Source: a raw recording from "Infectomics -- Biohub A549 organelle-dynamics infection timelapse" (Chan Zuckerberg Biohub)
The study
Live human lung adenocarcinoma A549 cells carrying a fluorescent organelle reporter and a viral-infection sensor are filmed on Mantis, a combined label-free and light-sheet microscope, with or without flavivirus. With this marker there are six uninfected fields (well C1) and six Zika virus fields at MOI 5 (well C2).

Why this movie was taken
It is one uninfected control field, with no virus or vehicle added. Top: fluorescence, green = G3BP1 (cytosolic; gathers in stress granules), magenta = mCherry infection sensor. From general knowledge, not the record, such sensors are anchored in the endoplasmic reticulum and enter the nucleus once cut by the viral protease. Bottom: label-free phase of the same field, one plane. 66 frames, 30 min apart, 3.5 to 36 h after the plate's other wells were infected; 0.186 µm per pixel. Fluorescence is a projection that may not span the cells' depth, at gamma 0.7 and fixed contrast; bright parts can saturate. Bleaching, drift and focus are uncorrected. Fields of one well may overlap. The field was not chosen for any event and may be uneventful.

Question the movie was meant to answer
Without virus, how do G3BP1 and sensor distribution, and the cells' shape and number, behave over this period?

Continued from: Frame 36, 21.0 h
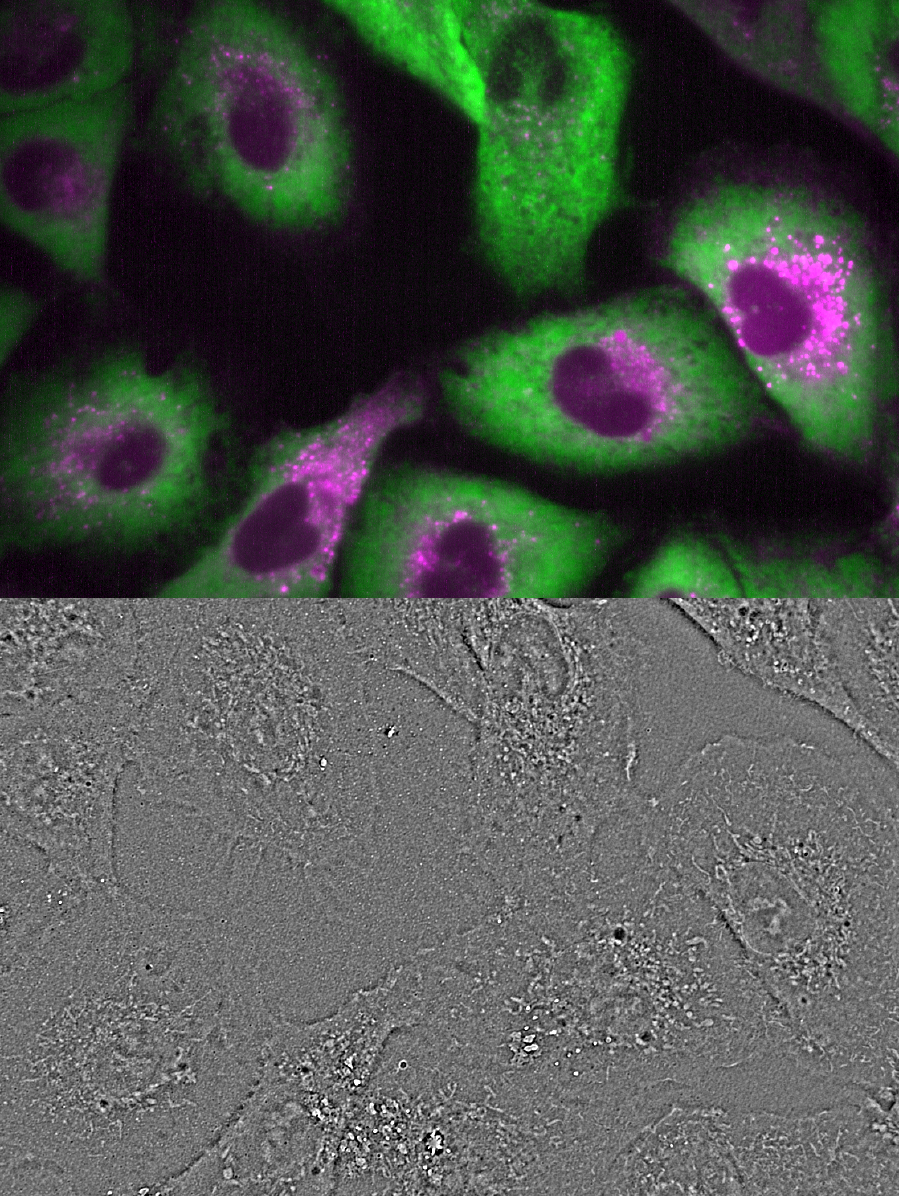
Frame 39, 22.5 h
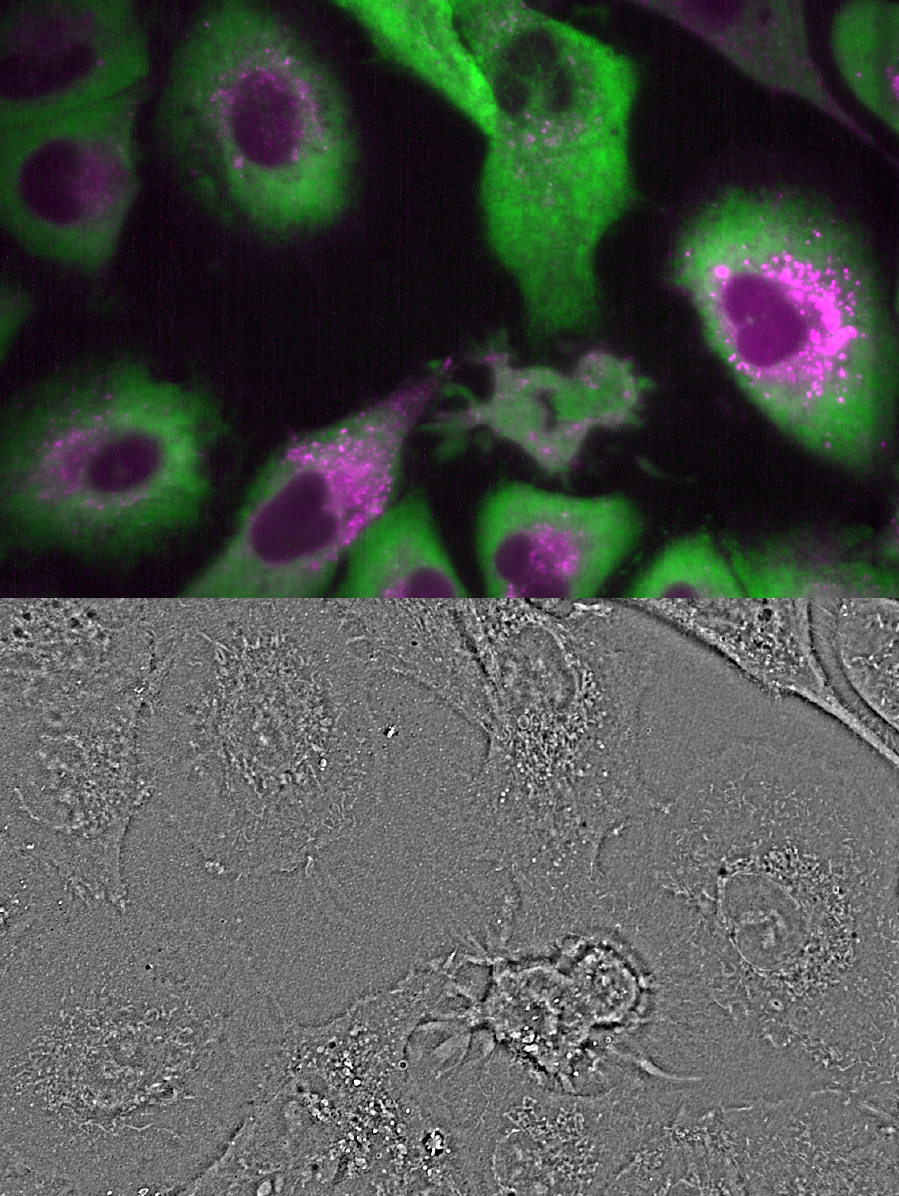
One cell divides here, and the lobed cell has entered mitosis. The cell below them, flat at 21.0 h, is rounded at 21.5 h. G3BP1 fills it without a nuclear shadow except for a central bar, as expected once the envelope breaks down and chromosomes align. By 22.0 h two daughters are respreading, and by 22.5 h both have nuclei that exclude G3BP1.

The lobed nucleus becomes mottled at 22.0 h, with thread-like sensor membrane between its lobes, which suggests condensing chromatin and envelope remodelling. Its dark territories lose roughly a third of their mCherry while the cytoplasm gains some. A soluble nuclear pool escaping as the envelope opens would do this, though condensing chromatin could also exclude it. By 22.5 h the cell has contracted into an irregular body on retraction fibres, its nuclear outline gone and its sensor cluster dispersed around one curved dark band, probably chromosomes gathered into a metaphase plate. A single plate makes a multipolar spindle less likely despite the odd nucleus, but the blebby, two-part outline leaves an abnormal division or early death possible; respreading would decide. Its dimmer G3BP1 may partly reflect height beyond the projection.

Even these cells form no stress granules. Mixing of sensor and nuclear contents during mitosis would not mean protease cleavage.

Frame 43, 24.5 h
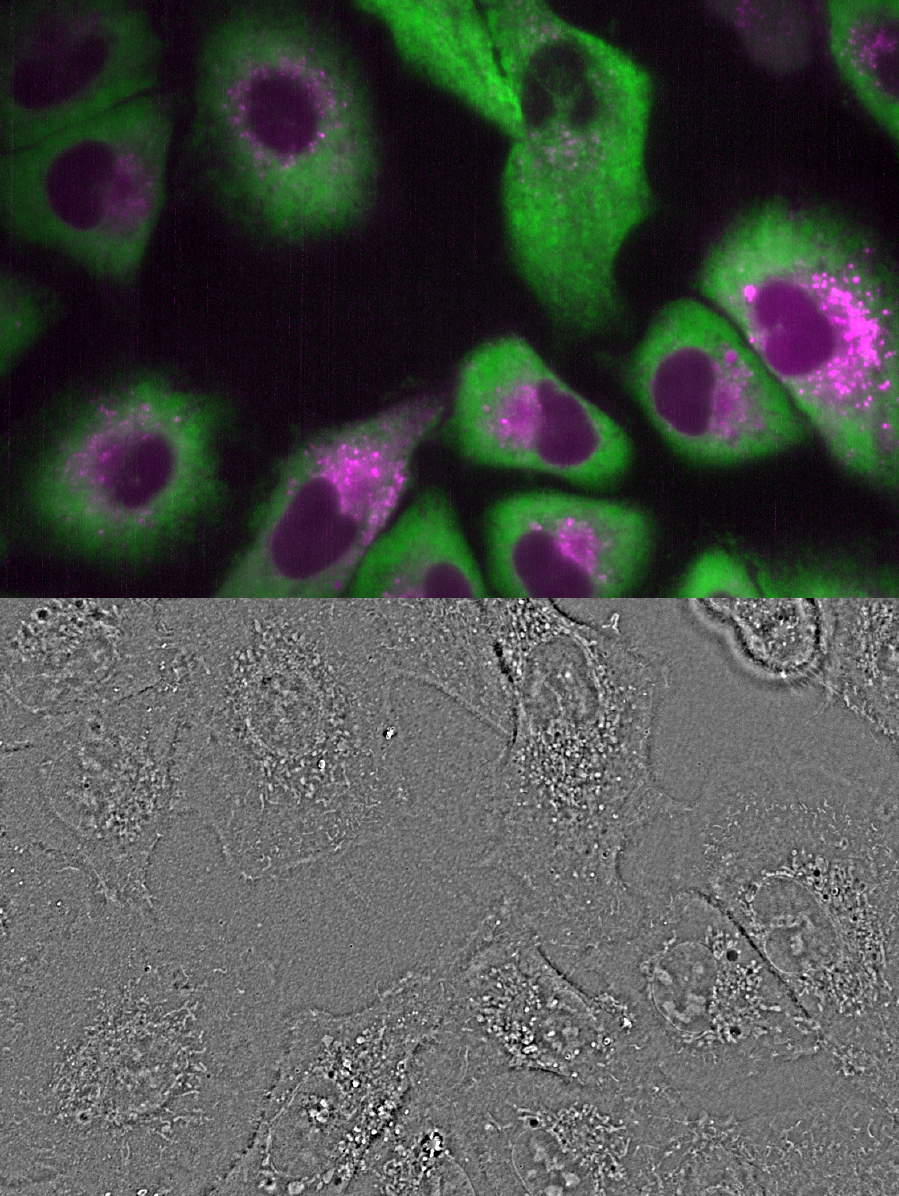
The lobed cell has completed a two-way division, so neither early death nor a multipolar split occurred. By 23.0 h two daughters are already spreading, each with one nucleus that excludes G3BP1, though equal chromosome sharing cannot be judged. With one chromosome band at 22.5 h, the blebby outline then was probably an uneven rounding in metaphase, and anaphase, cleavage and nuclear re-formation all followed within 30 min. The nuclei enlarge over the next hour, probably as chromatin decondenses and nuclear import resumes. G3BP1 brightens again as the cells flatten, supporting height as a cause of its earlier dimness. Sensor membranes gather beside each nucleus. In the daughter beside the sensor-rich cell, whose nucleus can be read clear of them, nuclear mCherry returns to about the mother's level but no higher, as expected if a small soluble pool is re-imported while uncut sensor stays with the ER. That daughter settles along the sensor-rich cell, forming a smooth boundary.

At the upper edge, a flat, G3BP1-poor cell abruptly rounds by 24.5 h, its nuclear shadow no longer evident; mitotic entry is likely, but detachment remains possible. No stress granules appear.

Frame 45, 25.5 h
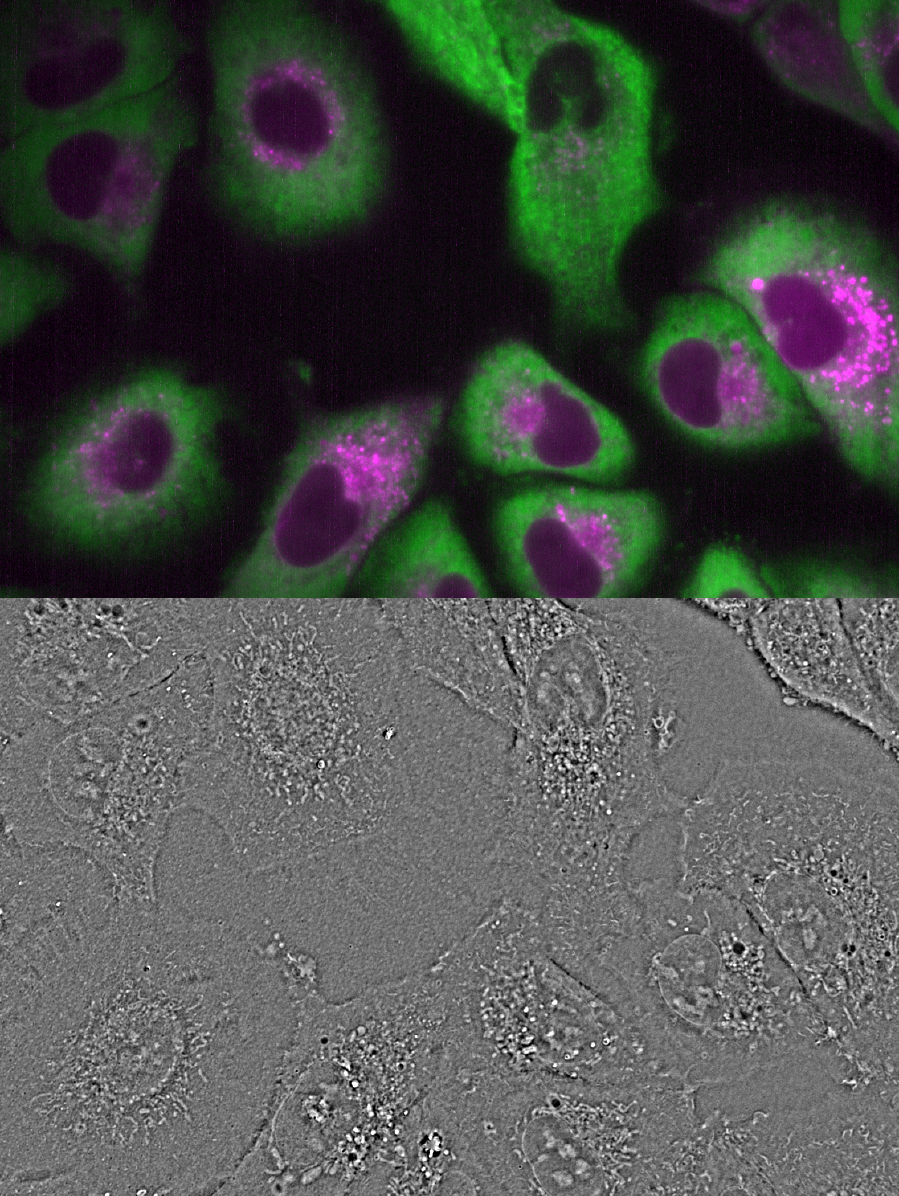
The rounded cell at the upper edge was probably in mitosis rather than detaching, because it reattaches within an hour. By 25.0 h its halo has faded and it is spreading. By 25.5 h there are two flattening bodies with thick margins side by side, apparently daughters, although cleavage was missed and one is cut off by the field edge. Proliferation therefore continues under imaging.

The lobed cell's daughters have settled into interphase, with little further nuclear growth. In the daughter farther from the sensor-rich cell, the sensor membranes draw into a tighter cluster at the nuclear indentation, probably as dynein gathers them around the centrosome.

The advancing sensor-rich, G3BP1-poor process broadens while its cell raises a new ruffle on the flank by 25.0 h, which sits farther from the tip by 25.5 h. Actin assembly is probably shifting away from the crowded front. The long-necked cell also ruffles along its free side.

G3BP1 stays diffuse, and nuclear mCherry is unchanged.

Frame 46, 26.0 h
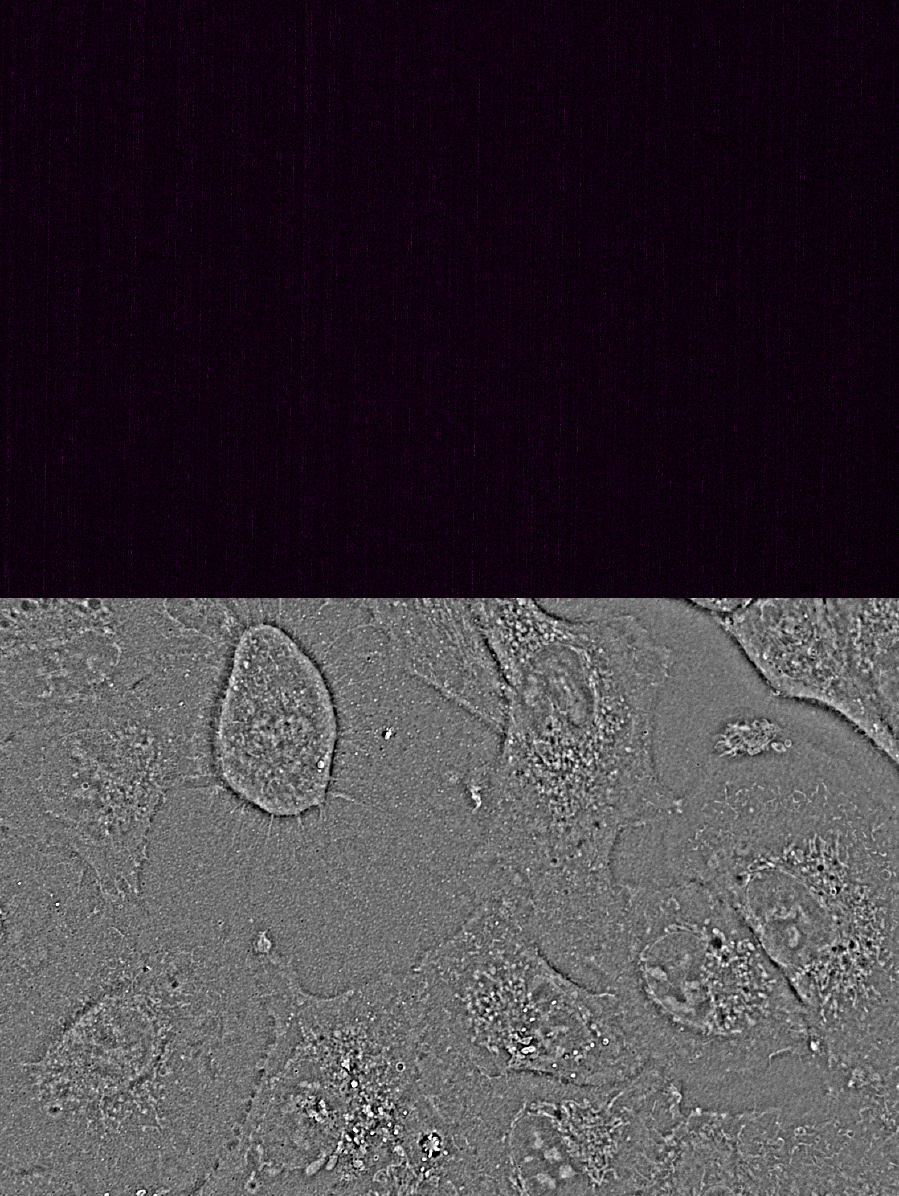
The isolated flat cell near the field's upper left, which wore a ring of sensor around its nucleus, has rounded up within 30 min, most likely to enter mitosis. Its wide lamella is gone; a compact, thick-edged body remains, tied to the substrate by radial retraction fibres, and no nuclear outline is evident in phase. Earlier roundings here were followed by respreading daughters, so cortical tension and loosened adhesion before division fit best. Detachment or early death remains possible, although the smooth margin shows no obvious blebbing.

Fluorescence is missing from the whole field while phase shows intact neighbours, so this is an acquisition dropout rather than loss of reporters; G3BP1 granules, nuclear sensor and chromosome state cannot be judged.

The neighbours stay spread, with granular or filamentous organelles around their nuclei. The long-necked cell's free-side ruffle is gone, while a new one stands in front of it, probably on the sensor-rich cell's outer lamella, so edge activity continues.

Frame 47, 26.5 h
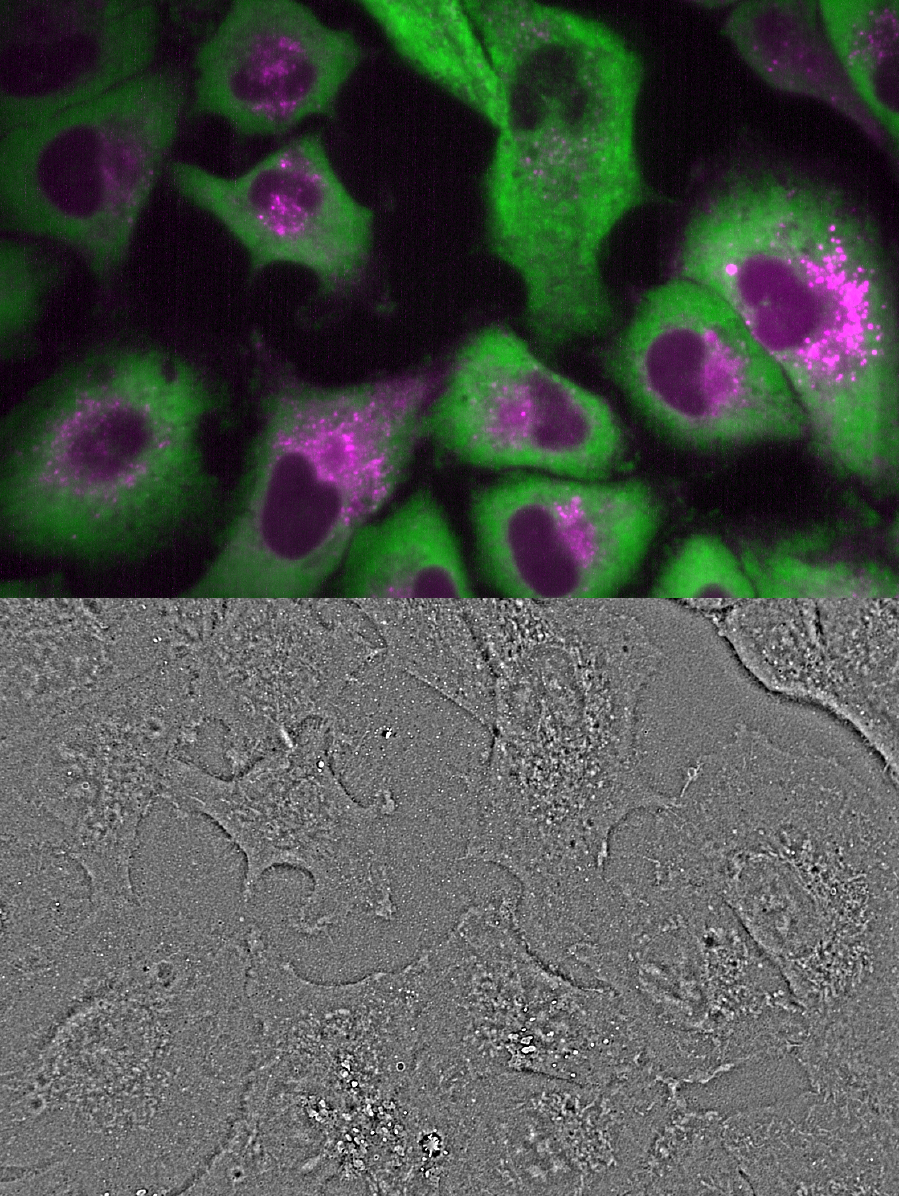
The cell that rounded at 26.0 h has divided, so detachment or early death is ruled out. Two daughters now lie on either side of its former centre, along its long axis. Each has a small G3BP1-poor nucleus, so envelopes have reformed and cytoplasm and nucleus are again separate. That cell was probably already well into mitosis at 26.0 h, although chromosome alignment and cleavage fell between frames. The lower daughter is respreading through several pointed arms with concave edges between them, perhaps guided by adhesions left along the retraction fibres; actin assembly then has to fill the gaps.

Sensor puncta crowd beside and over both young nuclei. Sensor membranes inherited through mitosis and projected through thick cells explain this better than protease cleavage, and the established nuclei show no clear rise.

G3BP1 is back at comparable brightness and still diffuse, which confirms the earlier acquisition dropout. The daughters form no stress granules, so proliferation continues without a visible translation-stress response.

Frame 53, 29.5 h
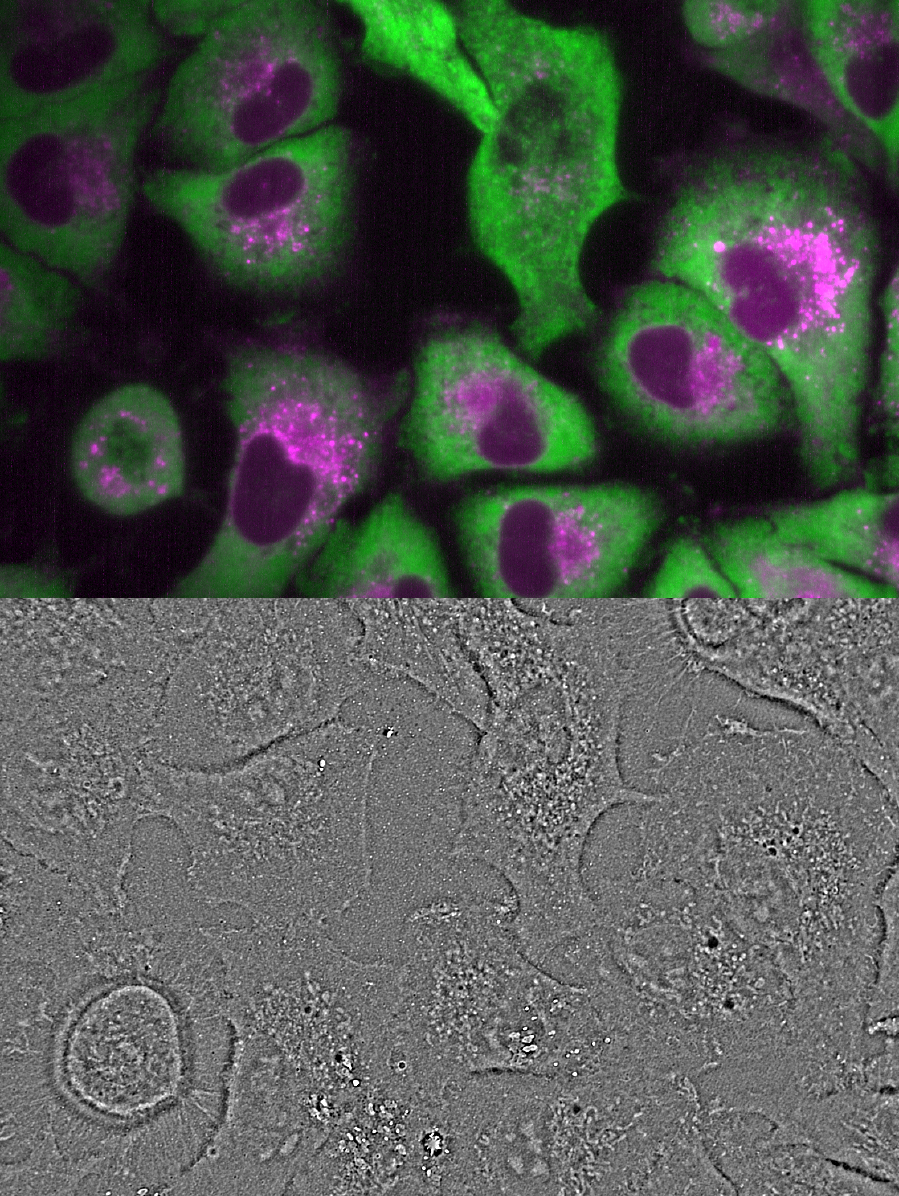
The ring-marked cell at the lower left has entered mitosis. It is flat with a clear nucleus at 29.0 h, but by 29.5 h is a smooth, thick-edged sphere on radial retraction fibres, as expected when cortical tension rises and adhesions loosen. Its sharp nuclear outline and weak nuclear mCherry are gone; G3BP1 surrounds a ragged, dimmer centre, ringed by sensor clumps. Envelope breakdown with prometaphase chromosomes, or a metaphase plate seen face-on, fits best.

A cell crawling in at the upper edge behind a 27.5 h ruffle shows its nucleus at 29.0 h, then also rounds onto retraction fibres by 29.5 h. Mitosis is likely, but the field edge hides much of it.

The 26.5 h daughters spread, nuclei enlarging, and meet along a smooth boundary. Their sensor clears the nuclei and clusters on opposite, outward sides, supporting projection overlap rather than cleavage; they may be polarising apart.

The long-necked cell's dark nuclear shadow begins to fill with G3BP1: its darkest part rises from about a sixth of the cell's G3BP1 level at 25.5 h to about a third by 29.5 h. The cell has not rounded, so cytoplasm overlying the nucleus as it thickens is likelier than envelope breakdown. Elsewhere G3BP1 stays diffuse and out of nuclei, without stress granules.

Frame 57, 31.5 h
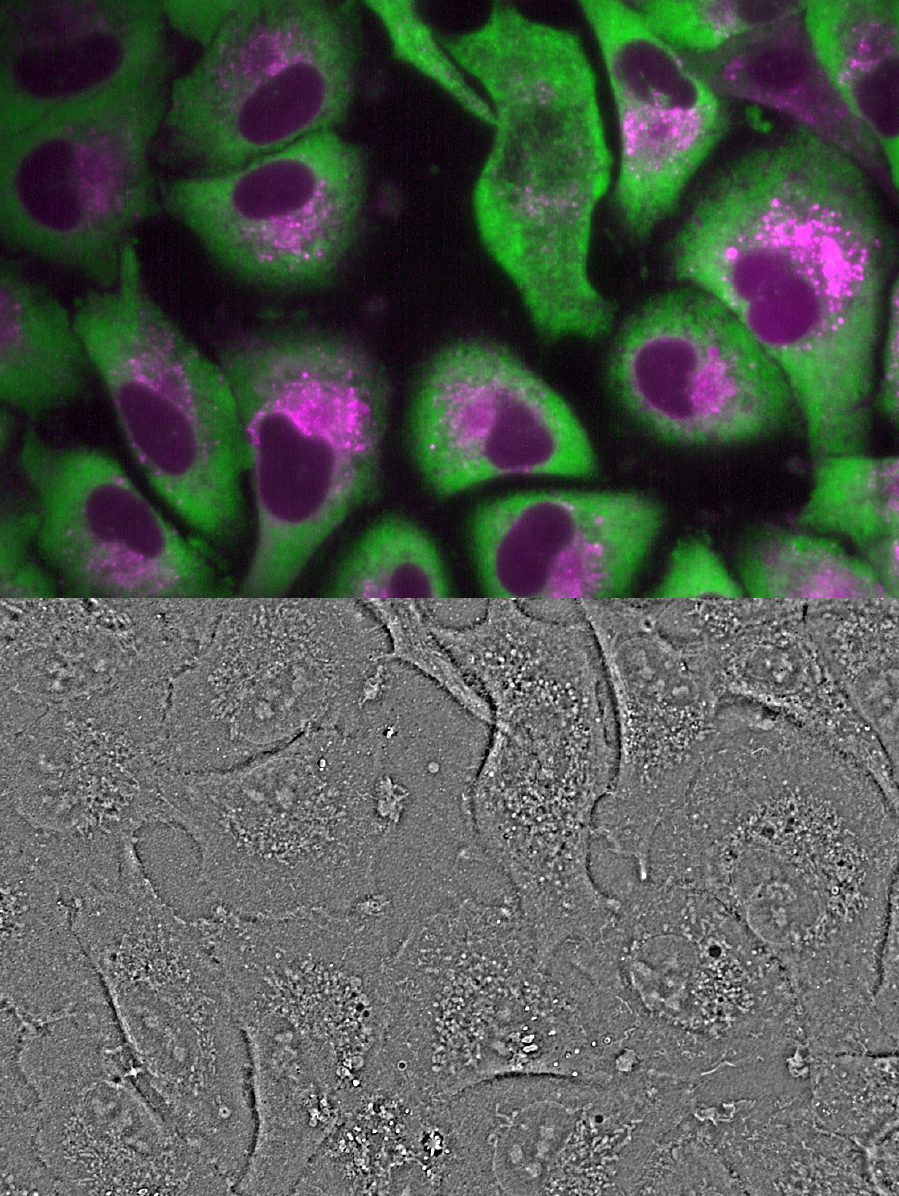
The rounded ring-marked cell completes division quickly. By 30.0 h it is two flattening daughters, each with a small G3BP1-excluding nucleus overlapped by sensor, so anaphase, cleavage and nuclear re-formation all fell within 30 min. Slower rebuilding follows: the nuclei enlarge and elongate, and sensor clears them by 31.0 h, gathering at opposite ends of the pair. That again favours overlapping membranes over protease cleavage. The daughters spread in parallel along a narrow cleft.

The upper-edge rounded cell also respreads, supporting mitosis over detachment. One apparent daughter enters beside the long-necked cell at 30.0 h and extends downward, with irregular ruffling near its tip by 31.0 h; a second, G3BP1-rich cell lies at the edge by 31.5 h, but cleavage was unseen. In the first daughter's nucleus, thin G3BP1-filled strands reach in from the sensor-cluster side, probably cytoplasm caught in folds of the re-formed envelope rather than nuclear granules.

The long-necked cell loses its pointed side spur as this neighbour arrives. Its nuclear shadow keeps filling, to nearly half the cell's G3BP1 level, while its margins sharpen in phase and organelles crowd over the nucleus. Compression by neighbours into a taller cell would explain both, though some nuclear entry cannot be excluded.

Elsewhere G3BP1 remains diffuse, and established nuclei show no sustained sensor rise.

